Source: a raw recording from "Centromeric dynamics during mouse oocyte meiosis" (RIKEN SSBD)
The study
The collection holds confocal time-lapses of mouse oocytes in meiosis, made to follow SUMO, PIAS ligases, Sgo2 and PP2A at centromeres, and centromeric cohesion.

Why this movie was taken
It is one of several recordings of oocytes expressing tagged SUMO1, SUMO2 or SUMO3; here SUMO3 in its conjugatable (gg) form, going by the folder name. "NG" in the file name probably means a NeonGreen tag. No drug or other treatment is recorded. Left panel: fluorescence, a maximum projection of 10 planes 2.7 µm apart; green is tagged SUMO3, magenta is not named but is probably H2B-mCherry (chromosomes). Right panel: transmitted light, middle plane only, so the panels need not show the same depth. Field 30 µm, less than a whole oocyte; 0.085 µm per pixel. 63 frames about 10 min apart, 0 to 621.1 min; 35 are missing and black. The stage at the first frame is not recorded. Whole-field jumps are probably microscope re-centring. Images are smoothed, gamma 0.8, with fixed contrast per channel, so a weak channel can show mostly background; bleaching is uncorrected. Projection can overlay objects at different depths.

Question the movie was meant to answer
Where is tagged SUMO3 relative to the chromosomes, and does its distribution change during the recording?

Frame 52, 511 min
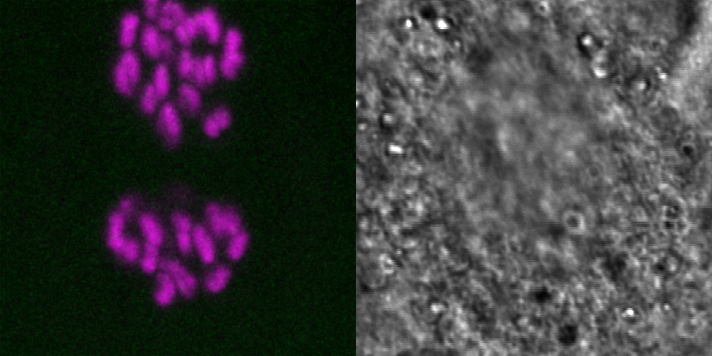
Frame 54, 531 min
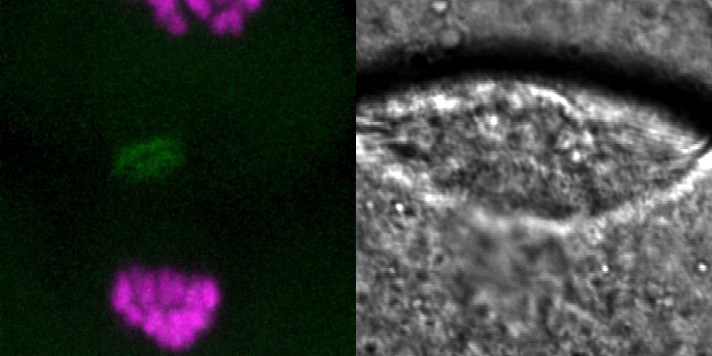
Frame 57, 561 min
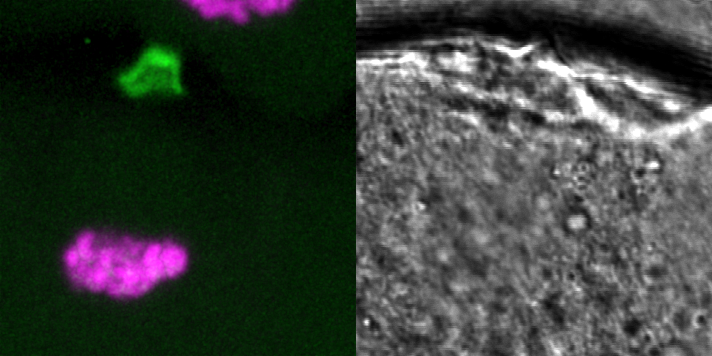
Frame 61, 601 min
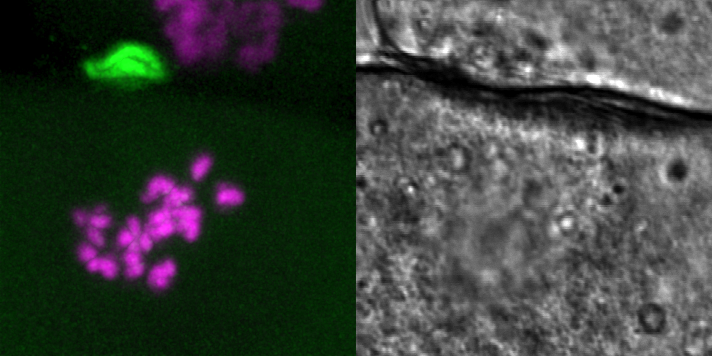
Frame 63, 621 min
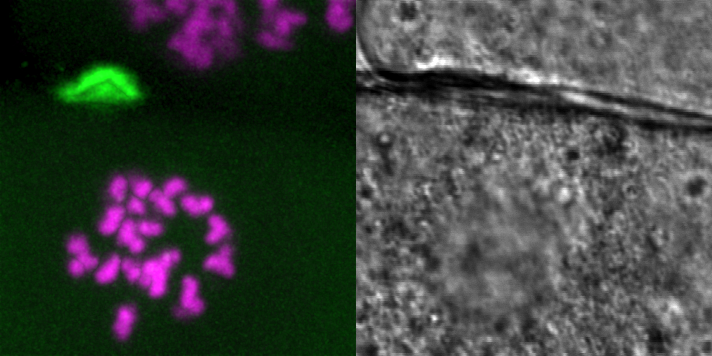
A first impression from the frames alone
SUMO3 forms a domed two-layer body with a chevron-shaped dim seam, and its two layers become unequal. Seen in frames: the two-banded patch of 531 min becomes a cap-like body, convex toward the polar body, with a thin dim seam at 601-621 min. By 621 min the oocyte-facing layer is dimmer than the polar-body-facing one. Established knowledge: midbodies have a dense core that can exclude fluorescent proteins or antibodies, and mouse oocyte meiotic midbodies have been described as having a specialised cap. Inference: SUMO3 may mark midbody-flanking or cap material, with different retention on its two sides. If it is conjugated SUMO, the substrates could help seal the egg from the polar body. The brightest parts are near display saturation, so the ratio between layers needs raw values.

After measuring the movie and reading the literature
SUMO-tagged midbody domes toward the polar body
In four mouse oocytes that finished their first division on film, tagged SUMO gathered in one bright body at the junction between egg and polar body, measurably domed toward the polar body in three and by eye in the fourth; the shape resembles an already described midbody cap, while the dim seam and the growing inequality of two layers rest on one oocyte and are only partly borne out.

First, what could not be tested: there is no midbody or membrane marker, no non-conjugatable SUMO, no free fluorophore and no unprojected planes. Identity, conjugation and mechanism are therefore inferred.

When the mouse oocyte finishes its first division, a bridge of microtubules with a dense midbody links egg and polar body. In this movie tagged SUMO3 appears there 20-30 min after anaphase onset as a faint two-banded patch (frame 54) and becomes the brightest green body in the field, about 7 by 3.6 um and domed toward the polar body. The same junction body is present in 4 of 4 oocytes followed through division (two SUMO3, one SUMO2, one SUMO1) and absent in two that end before telophase. The dome is measured in 3 of 4; the SUMO2 case is by eye only.

The finer claims are narrower. The polar-body side is brighter in 2 of 4 oocytes (main and L25); SUMO2 shows no difference (0.90 [0.69-1.03]), SUMO1 is a single layer that rounds up at the end, and a faint early L25 frame leans the other way. The seam is clear in 2 of 4 telophase frames of one oocyte (54 and 61), weak at 57 and 63, and unconvincing in 3 sister movies. The layers do not grow unequal steadily: egg/polar-body ratio is about 0.79, 0.57, 0.72 and 0.38 at 54, 57, 61 and 63, and other estimates at 54 and 61 are nearer to equality. Green is clipped at 61 and 63, so those values use a magenta copy that may be bleed-through.

Could processing have made it? The body and dome, no. Overlay cannot create a dim line in a maximum projection, but planes 2.7 um apart in a body 3-4 um thick, with tilt, could produce the changing ratio. Differential retention is not supported; sealing is untested.

The nearest paper I opened, PMC10654508, describes a mouse oocyte midbody cap of MKLP1 and RACGAP1 that always bulges toward the polar body, with PRC1 discs beside a dark zone and new translation on the egg side. That cap resolves by late telophase, near the time at which this dome is still strong. SUMO at mitotic midbodies is known; a fixed-oocyte study reports SUMO-2/3 only on chromosomes at anaphase I. What may be new is tagged SUMO in a body of this shape. The probable source, Ding et al. 2018, was not readable and may already show it. My reading is a meiotic midbody with cap-like geometry (0.75); conjugated SUMO in the cap is possible (about 0.3), trapped or locally made protein a real rival.

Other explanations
1. Expressed protein made or trapped in the midbody, not conjugated. For: poly-A RNA, ribosomes and new translation are enriched in this midbody, on the egg side of the cap (PMC10654508); all three isoforms give the body; a magenta copy is present in the body, so trapping of the red reporter is not excluded. Against: the brightest rim is on the polar-body side in main and L25, although not shown in L17 or L4. Likelihood 0.35.

2. Layers and their change produced by tilt, 2.7 um plane spacing, maximum projection, smoothing and green clipping. For: the ratio is non-monotonic and method-dependent; no seam in 3 sister movies. Against: a dim line in a maximum projection needs low signal in every recorded plane along it, so overlay alone cannot create it, though planes missed between slices and two structures at different depths could. Likelihood 0.6 for the change over time; 0.3 for the side bias.

3. Different retention on the two sides, or SUMO-dependent sealing of the egg: untested. Likelihood below 0.1.

4. Debris or an aggregate: small extra green spots exist near the body in L17 and L4, but the junction position in 4 of 4 oocytes argues against it. Likelihood 0.05.

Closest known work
Nearest: PMC10654508 (opened), mouse oocyte meiotic midbody cap. Same: cell, approximate time window, dome toward the polar body, two discs flanking a dark zone. Differs: markers are MKLP1, RACGAP1, PRC1 and nascent protein; no SUMO in the passages returned. Left as new: only that tagged SUMO1, 2 and 3 are in a body of this shape.
PMC7390632 (opened), human cells: SUMO accumulates at the midbody in cytokinesis, and KIF4A SUMOylation promotes abscission. Differs: mitosis, no cap or sidedness.
PMC11496499 (opened), fixed mouse oocytes: SUMO-2/3 only on chromosomes at anaphase I. Differs: telophase not among the stages listed; no midbody signal described.
PMC13689505 (opened), review of the ring-plus-cap architecture; no SUMO in the passages returned.
PMC4616058 (opened), SUMO protease SENP3 between separating chromosomes at anaphase-telophase I; the protease, not SUMO.
PMC2265688 (opened), review: septin SUMOylation on only the mother side of the yeast bud neck; a sidedness precedent.

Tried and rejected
Green layer ratios at 61 and 63: rejected for saturation; magenta used as an indirect readout, which cannot separate bleed-through from real red reporter.
Egg-side versus PB-side window means: not used, because the two windows are not symmetric about the body centre and favour the PB side.
Integrated brightness: a lower bound once clipped.
Per-column peaks: noisy at the rims, so an edge-aligned mean with bootstrap was added; the two methods disagree on the ratio at 54 and the central mean of a check differs at 61.
Egg-layer fits at L25 frame 50 and L4 frames 58-59: unstable, not used.
The polar-body direction in each movie was set by eye from the chromosome sets and transmitted light, not measured.
Earlier wording that all sister movies are brighter on the polar-body side was withdrawn: only L25 shows it.

